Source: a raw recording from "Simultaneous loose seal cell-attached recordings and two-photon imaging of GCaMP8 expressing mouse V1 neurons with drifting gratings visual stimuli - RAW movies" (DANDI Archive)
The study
The authors test jGCaMP8 calcium sensors, with jGCaMP7f and XCaMP-Gf also in the collection, in layer 2/3 of mouse primary visual cortex. Sensors are delivered by AAV (synapsin promoter). In lightly anaesthetized mice, imaging is combined with loose-seal recording of one neuron's action potentials.

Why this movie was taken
It is one of many recordings pairing fluorescence with spikes, not chosen for what it shows. Cell bodies and neuropil express jGCaMP8f, brighter as calcium rises with firing. Top panel: fluorescence, fixed contrast. Bottom: dF/F of the same field against each pixel's 25th percentile in this clip, black -12.4% to white +151.4%. The pipette-recorded putative pyramidal neuron is about 12% from the left and 48% from the top of each panel. Full-field gratings (1 Hz) drift at 90 deg 0.0-0.9 s, 135 deg 2.9-4.9, 180 deg 6.9-8.9, 45 deg 10.9-12.9, 315 deg 14.9-16.9, 45 deg 18.9-20.9, 135 deg 22.9-24.9, 90 deg 26.9-28.9, 45 deg 30.9-32.8. Clip 0-32.8 s, the end of a longer recording; 20 raw frames (122 Hz) averaged per frame, about 0.16 s, hiding faster changes. Pixels 0.42 µm. Lightly smoothed; no motion or bleaching correction.

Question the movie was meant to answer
Does fluorescence change in the recorded neuron or elsewhere in the field, when, and how does it relate to the gratings and spikes?

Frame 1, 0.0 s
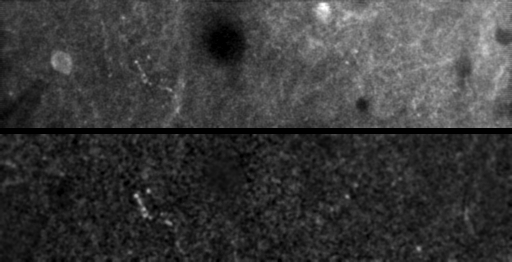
This is layer 2/3 of mouse visual cortex, where pyramidal neurons receive visual input through dendrites embedded in a dense neuropil of other cells' axons and dendrites. When a neuron spikes, voltage-gated channels admit calcium. jGCaMP8f binds it and brightens, then dims as pumps and buffers clear the calcium. Many cells in mouse V1 prefer particular grating orientations or directions, so the drifting gratings test which structures respond, while the loose-seal pipette reports spikes from one soma.

That soma is resting: the pipette records no spike here, and although the sensor makes its cytoplasm visible, it does not stand out in dF/F with the 90 deg grating already on. The network around it is not at rest. The wider neuropil sits about 10% above its quiet level, probably the pooled activity of many axons and dendrites. A thin beaded process between this neuron and the large dark round profile is far higher, up to about 90% above its own baseline, with calcium raised at several swellings in a row. The string of beads suggests an axon with boutons, though a thin spiny dendrite is possible, and nothing here connects it to the recorded cell. A few isolated puncta and a fine process on the far side are also raised. The unlabelled dark profiles are probably blood vessels. One frame cannot show whether the grating drove this activity or it began earlier.

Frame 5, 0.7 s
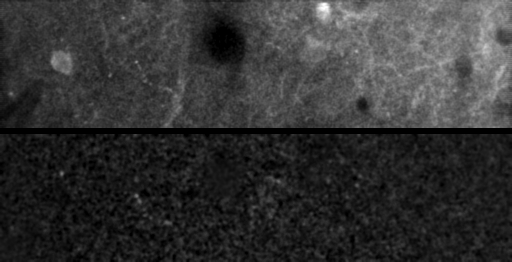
The opening bout of network activity is ending while the 90 deg grating still drifts. The wider neuropil falls from about 10% to about 3% above its quiet level by 0.7 s. The beaded process clears its calcium with it, from a bright chain to a few faint beads, as expected if its firing slackened and pumps and buffers removed the calcium. Isolated jGCaMP8f responses to single spikes usually decay faster than this, and the beads nearer the large vessel hold up until about 0.3 s, so a few further spikes probably prolonged the signal. The activity does not last as long as the stimulus. It could follow one phase of the 1 Hz cycle, or be spontaneous.

A separate punctum just outside the recorded soma rises strongly by 0.3 s and stays up through 0.7 s, probably a bouton or spine of unknown parentage. The soma takes no part: its calcium stays at baseline and the pipette records no spike, so it is not this cell's own firing that raises the punctum.

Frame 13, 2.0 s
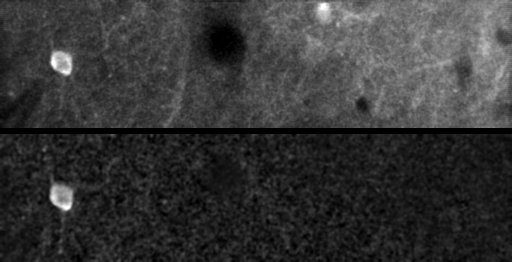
The recorded neuron has begun to fire repeatedly. The loose-seal pipette picks up its spikes from 1.2 s, and its soma is already slightly raised in the frame labelled 1.1 s, about 34% above baseline by 1.3 s, 64% by 1.8 s and nearly 100% by 2.0 s. The signal builds for over half a second because new spikes keep adding calcium faster than pumps remove it. The rim leads the centre, about 40% against 24% at 1.3 s and 106% against 78% at 2.0 s. Since dF/F normalizes each site to its own baseline, this is more than sensor distribution; calcium probably reaches the nucleus late. Thin processes above and below the soma brighten at 1.5 s and again at 2.0 s, consistent with action potentials invading its neurites and opening calcium channels there.

The 90 deg grating ended at 0.9 s, so this activity falls between stimuli: spontaneous firing or a delayed offset response. The distant neuropil lifts only slightly, by about 3% as the soma climbs, so the cell fires far more strongly than the network average.

The beaded process and the punctum beside the soma have nearly emptied by 1.1 s, before the soma's main rise.

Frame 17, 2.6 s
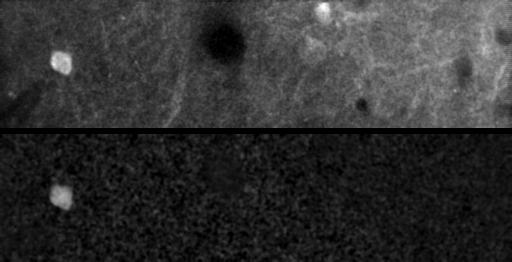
The recorded neuron ends its first run of firing and clears its calcium. The pipette counts 28 spikes between 1.2 and 2.2 s, and the soma peaks near 150% above baseline at 2.1-2.3 s, then drops to about 70% by 2.6 s. The processes above and below it are brightest at 2.1 s and lost in the noise by 2.6 s. Thin neurites have more membrane per volume, so their pumps empty them sooner than the soma. The somatic decay, a time constant of roughly half a second, is slow for this sensor; jGCaMP8f decays more slowly after sustained spiking [PMC12045362], so the lingering glow need not mean more spikes.

At 2.1 s, several thin segments between the soma and the large vessel brighten too, then fade. Their timing suggests they are this cell's own branches, but no continuous link is visible.

The soma's centre catches its rim by 2.3 s and then stays higher, about 87% against 62% at 2.6 s. Calcium, or calcium-bound sensor, probably enters the nucleus late and leaves it slowly.

The run ends before the 135 deg grating starts, and its peak more than 1 s after the last one favours spontaneous firing. A small neuropil rise, about 6%, peaks with it, so the local network may be briefly more active too.

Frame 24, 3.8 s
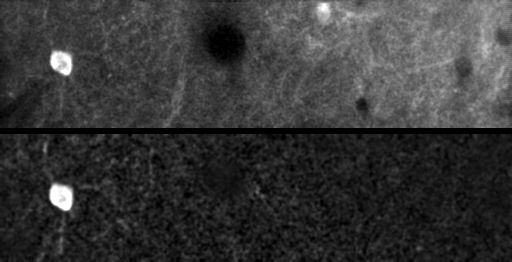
The recorded neuron finishes clearing its first calcium load, then fires a second, stronger bout, this time while the 135 deg grating is drifting. Its soma decays smoothly to about 18% above baseline by 3.3 s, with no rise in the first few tenths of a second after grating onset at 2.9 s. The pipette records spikes from 3.5 s, and calcium turns up in the frame labelled 3.4 s, exceeds 110% by 3.6 s and reaches the top of the dF/F scale by 3.8 s.

The rim again leads and the centre fills later, supporting delayed calcium entry into the nucleus. Processes above and below the soma light up at 3.6 s, and by 3.8 s a fine branch leaves its side toward the large vessel, consistent with spikes invading several neurites.

The roughly 0.6 s delay exceeds typical V1 latency, but would fit a preferred phase of the 1 Hz grating. The earlier bout between stimuli keeps spontaneous firing equally plausible. The distant neuropil, at its lowest at 3.1-3.3 s, climbs by several per cent as the cell starts to fire, so the soma may be joining a local network event rather than acting alone.

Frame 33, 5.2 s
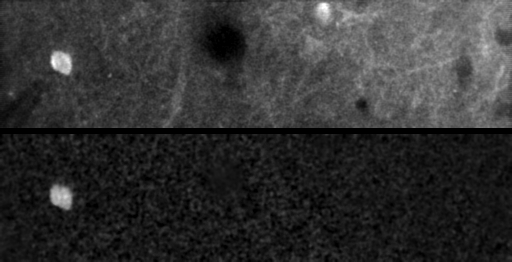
The recorded neuron keeps firing through the second half of the 135 deg grating, with a lull and a final surge, and stops as the grating ends. The pipette counts 33 spikes from 3.5 to 4.9 s. Its soma peaks near 165% above baseline at about 4.1 s, though the brightest parts reach the display limit, sags only to about 128% by 4.8 s, far more slowly than it falls once spikes stop, then jumps at 4.9 s as its upper and lower processes relight. By 5.2 s those processes are lost and the soma has dropped to about 90%.

By 3.9 s the side branch can be followed farther toward the vessel. A separate thin segment there brightens at 3.8-3.9 s and again at 4.9 s, strengthening the case that it belongs to this cell.

The network is active too. The neuropil climbs to about 10% above its quiet level at 4.6 s and is back near it by 5.2 s. A punctum beside the vessel and a pair beyond it load calcium between 4.1 and 4.9 s, together with a short oblique segment; they stay raised while this cell's neurites fade, so they probably report other neurons. A stimulus-driven response and a spontaneous network event are both possible.

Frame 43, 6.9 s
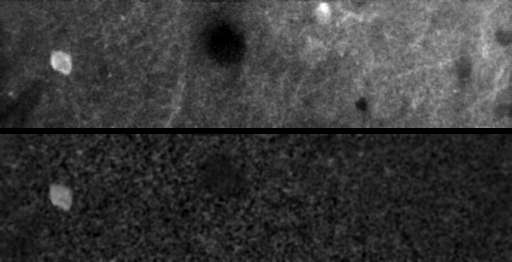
The recorded neuron clears the calcium from its last bout, then fires again in the gap between gratings. Its soma falls smoothly to about 30% by 6.1 s, with no new spikes, and is still raised when the next load arrives. The pipette counts 8 spikes from 6.3 to 6.7 s; calcium doubles at 6.4 s, reaches about 100% at 6.6 s, and is down to about 63% by 6.9 s. The rim leads once more, and by 6.9 s the nuclear region matches it. The process below the soma relights only at 6.6 s, and more weakly than in the second bout.

The 135 deg grating stopped at 4.9 s and the 180 deg one is only just starting, so neither readily explains this firing. Bouts beginning at 1.2, 3.5 and 6.3 s, with and without a stimulus, favour spontaneous bouts every two to three seconds over a grating-phase response.

The neuropil offers a source. It starts to lift in the same frames as these spikes and reaches about 7% by 6.9 s. Coherent neuropil fluctuations that do not depend on the stimulus are known in this layer and are stronger under light anaesthesia [PMC5519560]. The cell is probably recruited by such a network event, though the neuropil continues rising after its spikes stop.

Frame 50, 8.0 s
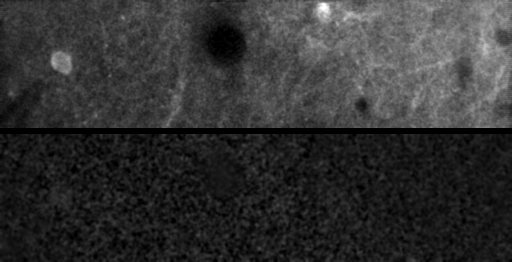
The local network becomes active during the 180 deg grating while the recorded neuron is silent and clears its calcium. The neuropil is already raised as the grating starts at 6.9 s, climbs to about 10% above its quiet level at 7.4-7.5 s, and falls to about 4% by 7.7 s. A visual response on top of an event that began before the stimulus would fit, as would a spontaneous event alone.

The recorded soma decays through this, from about 63% at 6.9 s to 34% at 7.4 s and 13% by 8.0 s, and the pipette records no spike between 6.7 s and about 8.1 s. A full cycle of the 1 Hz grating has passed, so no phase of it has driven the cell, although its neighbours' processes were active. The residual signal is spread through the centre at 7.5 s rather than confined to the rim, consistent with slow nuclear clearance.

Beyond the large vessel, one punctum brightens strongly at 7.4-7.5 s and its close neighbour more weakly at 7.5-7.7 s. The first was also active at 0.3, 2.3 and 4.6 s, in step with earlier neuropil rises, so it is probably a bouton or spine of another neuron that joins these network events.

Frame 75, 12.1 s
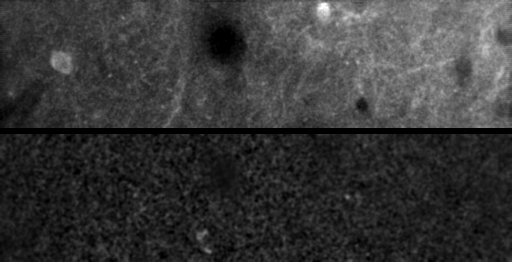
The recorded neuron fires once, then rests, while other structures take up activity around the 45 deg grating. The pipette records a single spike at 8.1 s, and the soma's decaying calcium steps from about 13% to 22% above baseline at 8.2 s. A faint trace remains at 8.7 s and is within a few per cent of baseline by 9.3 s, with no spike through 12.1 s. The gap of several seconds shows that the earlier bouts formed a cluster rather than a sustained rhythm.

The neuropil lifts to about 4-7% from 10.8 s, near grating onset at 10.9 s, and stays up through 12.1 s, a weak but lasting population response or another spontaneous event.

A short hooked neurite below the large vessel loads calcium from 11.2 s, about 0.3 s after onset, first at two hot spots. It is strongest near 11.8 s, when the spots reach about 40-70% above baseline, and begins to fade by 12.1 s. The recurring punctum beyond the vessel is bright at 11.8-12.0 s. With the recorded soma silent, the hook probably belongs to another neuron, as a stretch of axon or a locally active dendrite. Its timing suits a visual response, but one presentation cannot show tuning.

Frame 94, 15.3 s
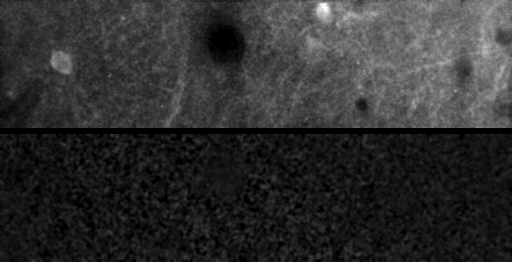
The recorded neuron stays silent through the rest of the 45 deg grating, the following gap and the start of the 315 deg one, while other neurons' processes carry brief calcium loads. The hook below the large vessel dips at 12.3 s, reloads at 12.6-13.0 s with its two hot spots brightest, and is almost empty at 13.1 s, just after grating offset. Its two peaks are about 0.9 s apart, which fits one load per cycle of the 1 Hz grating, though two cycles prove little.

A smooth, curved process at the field's far edge is faintly raised at 12.3 s, lights along its length at 13.1 s, and is nearly clear by 13.3 s. That suggests shared depolarization, perhaps spikes invading a dendrite, just as the grating ends.

From 13.9 s, with no grating on, the neuropil rises across the whole field to about 11% at 14.4 s, and several puncta beyond the vessel light with it. This is a spontaneous population event, as large as any during a grating, and the recorded cell neither spikes nor gains calcium. The brightest punctum was also active during the 45 deg grating, so it does not need that stimulus. The lift is almost over by 14.8 s, and the field is quiet by 15.3 s, about 0.4 s into the 315 deg grating.

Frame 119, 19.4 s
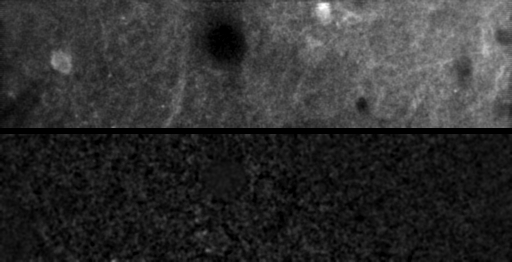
The recorded neuron is almost silent through the remaining 315 deg grating, the gap after it and the first half-second of the second 45 deg one. Its only activity is two spikes recorded at 18.2-18.3 s, between gratings, and the soma rises about 10% above baseline at 18.4 s before fading within a few tenths of a second. So small a rise barely shows in dF/F, which tells us how much weaker two spikes are than the early bouts. After ten seconds without a spike, this supports a cluster of strong early firing followed by sparse firing.

The 315 deg grating evokes little elsewhere: the neuropil is at its quietest for most of it, lifting by about 3% only at the end. A punctum at 17.4 s, after the grating, sits on one swelling of the beaded process, so it is probably an isolated load in one of its boutons. Just beyond the vessel, a short thin segment is faintly raised at 18.0 and 18.7 s, before the next grating, so probably spontaneously.

By 19.4 s, weak patches appear at the hook's two hot spots below the vessel, half a second into the second 45 deg grating. The hook loaded calcium during the first 45 deg grating too, so a weak repeated response is plausible.

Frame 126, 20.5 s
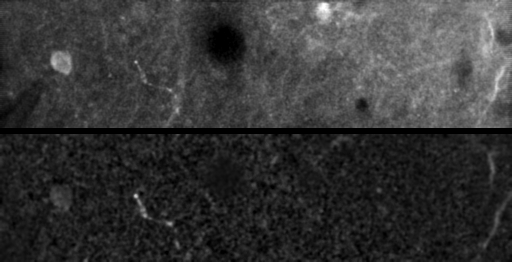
The recorded neuron fires a few spikes during the second 45 deg grating. The pipette counts 6 between 19.9 and 20.5 s, and the soma rises about 14% above baseline at 20.0 s and holds at 22-24% from 20.2 to 20.5 s, far below its early bouts, as expected for spikes spread over half a second. Firing starts 1.0 s into the grating. The first 45 deg grating evoked no spike, so this is no evidence of tuning; the neuropil is rising slightly at the same time, to about 5% by 20.5 s, and may be recruiting the cell.

A beaded process between this soma and the large vessel loads calcium separately. Two beads appear at 20.3 s, and the chain brightens strongly by 20.5 s, while the soma is no longer rising. This is the beaded process seen at the start, which was active while the recorded cell was silent, so it likely belongs to another neuron.

At 20.5 s two smooth neurites at the far edge light along their lengths. The upper one is the process that lit at 13.1 s, just after the first 45 deg grating, and was faintly raised late in that grating. That hints at a 45 deg preference, but the timing differs.

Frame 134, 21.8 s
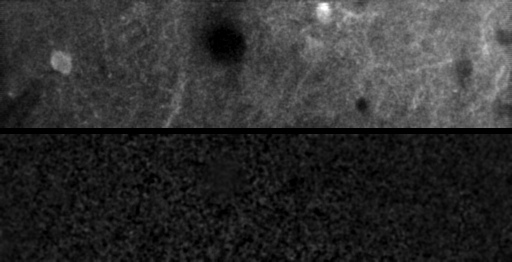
The beaded process takes on one last calcium load, peaking at 20.7 s, then empties quickly. Its chain falls to about two thirds by 20.8 s, a third by 21.0 s, and is near baseline by 21.3 s, as expected if firing stopped and pumps cleared its tiny volume. The 45 deg grating ended at 20.9 s, after the decline had begun, so the fall reflects firing that was already ending more than stimulus offset. All its swellings dim together, the ones nearer the vessel slightly faster.

The recorded soma clears its own calcium more slowly, from 24% above baseline at 20.5 s to 18% at 20.7 s and 8% at 21.0 s, with no spike after 20.5 s. It was level and then falling while the chain was still brightening, which supports separate neurons.

The two far-edge neurites dim separately, the lower by 20.7 s and the upper by 21.0 s, so they may not share a parent cell. By 21.8 s the field is quiet.

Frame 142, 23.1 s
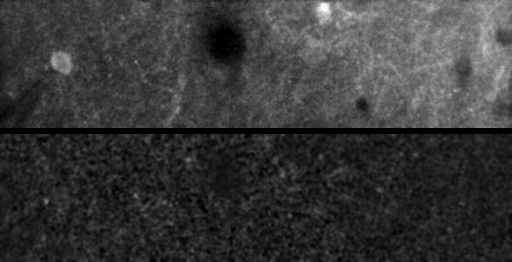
The local network becomes active again around the start of the 135 deg grating, and the recorded neuron takes part briefly. The pipette counts 3 spikes between 22.7 and 23.0 s, the first before the grating starts at 22.9 s. The soma, at baseline through 22.6 s, is up 11% at 22.8 s and 20% at 23.0 s, rising as a whole, and is already falling at 23.1 s. Neuropil beyond the large vessel follows, from about 1% at 22.6 s to 7% by 23.1 s.

Because both the spikes and the first neuropil rise precede the grating, this began spontaneously; the grating may then have strengthened it. A smooth neurite at the far edge also lights briefly at 22.8 s.

By 23.1 s several puncta stand out: one just outside the soma, one between it and the vessel, and others near and beyond the vessel. These are probably boutons or spines loading calcium in several neurons. The one between soma and vessel is a swelling of the beaded process, whose chain is raised by about a quarter, so that axon is weakly active too.

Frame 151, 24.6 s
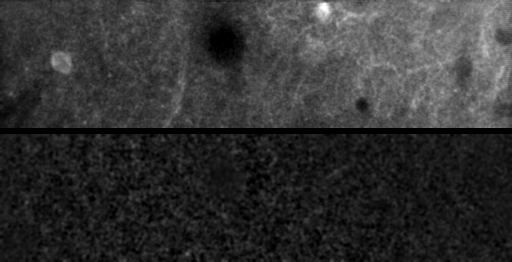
The network event peaks and ends while the 135 deg grating is still on, without further firing by the recorded neuron. The neuropil reaches about 10% above its quiet level at 23.6-23.9 s and is down to about 2% by 24.6 s. The soma sinks from its small rise to baseline, and the pipette records no spike after 23.0 s. During the first 135 deg presentation it fired 33 times, so this cell's match with that grating now looks more like coincidence, although ongoing brain state could also gate a response.

Other structures do repeat. The punctum beside the large vessel loads calcium from 23.1-23.3 s, holds at about 50-60% above baseline to 23.9 s and is gone by 24.6 s. The pair of puncta and the short oblique segment beyond the vessel rise with it. All are the same sites that lit during the first 135 deg grating, and none rose this way during any other grating so far. They are probably boutons or neurites of other neurons driven by this direction; many thalamic axons reaching this layer are direction-selective [PMC8918919]. They began about 0.4 s after onset here and 1.2 s in the first presentation, so their timing is not fixed, and two repeats make this a good candidate, not proof.

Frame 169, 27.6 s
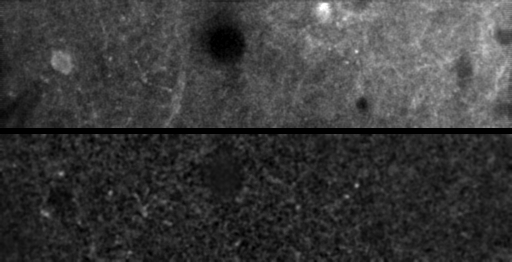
The beaded process resumes firing before the 90 deg grating, while the recorded neuron stays silent. A short stretch is raised by about a quarter at 25.4-25.6 s and back near baseline at 26.1 s. By 26.6-26.7 s calcium fills it over a longer path toward the large vessel, its first bead doubling, then it dims by 27.1 s. The grating starts only at 26.9 s, so this load is spontaneous, which weakens any link between its opening activity and that stimulus.

The network then activates after onset: the neuropil climbs from about 1% at 27.1 s to 10% at 27.6 s, a plausible visual response. The chain is still raised, and a second short arm meets one of its swellings, either a branch or a crossing neurite. A punctum just above the soma rises strongly from 27.4 s, and another beyond the vessel from 27.2 s. Both sites were also active during the opening 90 deg grating and not clearly between, so they may be boutons or spines of neurons preferring it.

A short process below the soma, beside the dark wedge, has been brightening gradually since about 26 s, before the grating. The recorded cell fires no spike and its soma stays at baseline, so none of this is its own activity.

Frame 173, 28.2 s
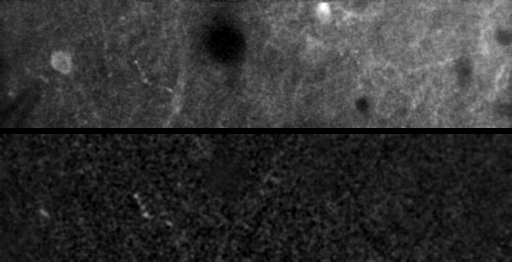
The beaded process takes on a stronger calcium load midway through the 90 deg grating. Its swellings brighten together at 27.9 s, peak near 28.0 s as the links between them fill, and are fading by 28.2 s, probably after a short run of spikes. If the clip's opening 90 deg grating also lasted 2 s, its activity then fell about 1.1-1.6 s after onset, close to the time of this peak. That revives a possible visual link, although it also fired before this grating and during a 45 deg one.

The second arm is lost by 27.9 s while the chain strengthens, so it was probably a crossing neurite, not a branch.

A smooth neurite at the far edge lights along its length at 27.9 s, then clears by 28.2 s, suggesting brief spike invasion of a dendrite. It is the lower of the two that lit late in the second 45 deg grating, so a strict 45 deg preference does not fit it.

The recorded neuron fires a single spike at 27.8 s. Its soma rises only about 5% above baseline, too little to stand out, which shows how easily one spike hides at this time resolution. The neuropil falls from about 10% to 3% by 28.2 s and most nearby puncta fade with it, as the network event ends.

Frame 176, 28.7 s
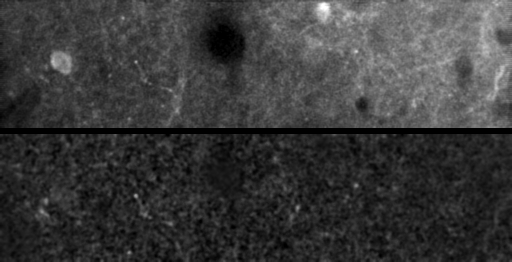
The recorded neuron fires a short burst late in the 90 deg grating. The pipette counts 5 spikes from 28.4 to 28.6 s; its soma goes from 7% above baseline at 28.4 s to 35% at 28.5 s and is still 24% up at 28.7 s. Five spikes close together give a larger rise than six spread over half a second did earlier, because calcium and bound sensor accumulate between them. The centre nearly keeps pace with the rim, so the nuclear lag of the early bouts is hard to see in so small a load.

The network joins in. The neuropil, which had dropped to about 1% at 28.4 s, climbs to 9% at 28.7 s. The beaded process, much weakened at 28.4-28.5 s, partly relights, and puncta and a short segment beyond the vessel rise with it. The soma's spikes come at the start of this event rather than its peak.

A short process below the soma, beside the dark wedge, has been raised for about two seconds and does not follow the soma's rise. So slow a change is unlike its calcium, and a local shift of tissue beside the pipette is a plausible alternative.

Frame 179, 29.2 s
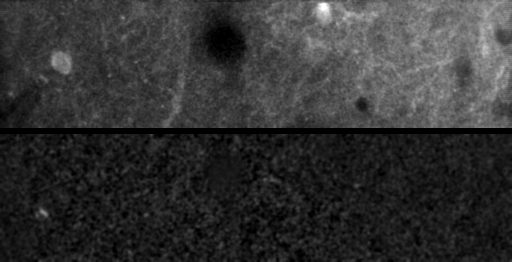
The network event ends with the 90 deg grating, and the recorded neuron clears the calcium from its short burst. The neuropil holds at about 8-9% through 28.9 s and falls to under 3% by 29.2 s. The beaded process fades with it: its upper stretch is still raised at 28.9 s, only a few beads remain at 29.0 s, and little is left by 29.2 s. This decline comes close to stimulus offset at 28.9 s, but with such irregular firing that may be chance. A punctum beyond the large vessel outlasts the chain slightly, then also clears. The soma sinks from about 14% at 28.9 s to 6% at 29.2 s, and no spike follows.

The short process beside the dark wedge behaves differently. It brightened gradually from about 26 s and has stayed 40-50% above baseline since about 28 s, through bursts and lulls alike. Sustained local calcium entry could do this, but neurites elsewhere in this field empty within a second. A local displacement of tissue beside the pipette is at least as likely, since the rest of the field does not move.

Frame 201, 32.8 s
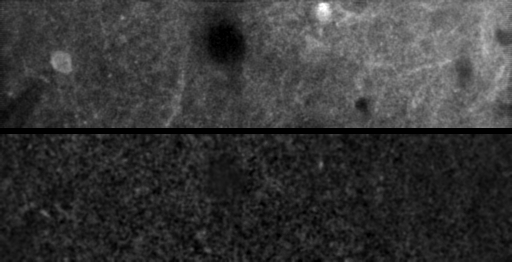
The recorded neuron stays silent through the gap and nearly all of the final 45 deg grating: the pipette records no spike after 28.6 s and the soma stays within about 3% of baseline. Of the three 45 deg presentations only the second drew spikes from it, six in all, so it shows no reliable response to that direction.

Other neurons respond weakly. The neuropil, at its quiet level in the gap, rises to about 4-7% from 31.3 s, a few tenths of a second into the grating. The beaded process fires once more: its chain fills with calcium to a peak near 31.5 s, about 0.6 s after onset, and is largely spent by 32.1 s. It loaded strongly in the second 45 deg grating and only briefly and weakly in the first, and it was also active outside gratings, so its tuning is unproven. The hook's lower hot spot rises again at 32.6 s, weakly.

The short process beside the dark wedge stays about 30-50% above baseline to the end, only slightly weaker after 31 s. Six seconds of gradual rise and plateau, also visible in raw fluorescence, fit a small local shift of tissue better than repeated firing. The wedge may be the pipette's shadow; if so, local disturbance could contribute.

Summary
Layer 2/3 neurons admit calcium through voltage-gated channels when they spike; jGCaMP8f brightens on binding it, then dims as pumps and buffers clear it. The recorded neuron started at rest, then fired three strong bouts: 28 spikes at 1.2-2.2 s between gratings, 33 at 3.5-4.9 s during the 135 deg grating, and 8 at 6.3-6.7 s between gratings. Its soma rose to about 150%, 165% and 100% above baseline. Thin processes above and below it brightened with the bouts and emptied sooner, while the soma's centre lagged its rim. From then on it fired only 18 spikes, seen as small somatic rises at 8.2, 18.4, 20.0-20.5, 23.0, 27.8 and 28.5 s.

The neuropil was not quiet: it rose by about 10% near 0, 4.6, 7.4, 14.4, 23.8, 27.6 and 28.8 s, and less at several other times. A beaded process, probably another neuron's axon, loaded at 0.0, 20.7, 26.7, 28.0 and 31.5 s, largely independently of this soma.

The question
Yes, fluorescence changes in both places. In the recorded neuron it follows the spikes: roughly 5-10% for one or two, 20% for three, 35% for five close together, 24% for six spread over half a second, and 150% or more for about thirty. The loads begin within a frame of the first spike and outlast the last one by about a second after strong bouts.

The relation to gratings is weak for this cell. Two of its three strong bouts fell in gaps; the first 135 deg grating came with 33 spikes, but the second with only three, starting before onset. One 45 deg presentation of three drew spikes. Spontaneous firing fits best, though too few repeats exclude tuning. The neuropil rose soon after several onsets, but its largest rise came in a gap, at 14.4 s. The clearest match to a direction is elsewhere: a punctum beside the large vessel, a pair beyond it and a short oblique segment loaded during both 135 deg gratings and in no other. Two puncta, one beside the soma, were active mainly during the two 90 deg gratings.

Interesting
1. The recorded neuron placed 69 of its 87 spikes in about five and a half seconds. Most of its bouts began as the neuropil started to rise, but the large neuropil event at 14.4 s left it silent. Stimulus-independent neuropil activity is coherent over hundreds of micrometres and stronger under light anaesthesia [PMC5519560], so network events may recruit this cell only in some brain states; an effect of the pipette is also possible. I am confident of the pattern, not its cause. Longer recordings with simultaneous field potential and unpatched neighbours would test it.

2. The soma's centre rose after its rim and stayed higher as the rim fell, suggesting slow calcium entry to and exit from the nucleus. I am moderately sure: in cultured hippocampal neurons the nuclear envelope caused no measurable delay [PMC1950097], and jGCaMP8f itself decays more slowly after sustained firing [PMC12045362]. Nucleus-targeted and nucleus-excluded sensors imaged faster would separate the two.

3. Small neurites followed grating direction better than the recorded soma did. The 135 deg sites repeated in both presentations, at different delays. I am fairly sure the sites are the same, but two repeats cannot establish tuning. Many repeats of each direction, with the parent axons traced, would show whether they are selective inputs and where they come from.

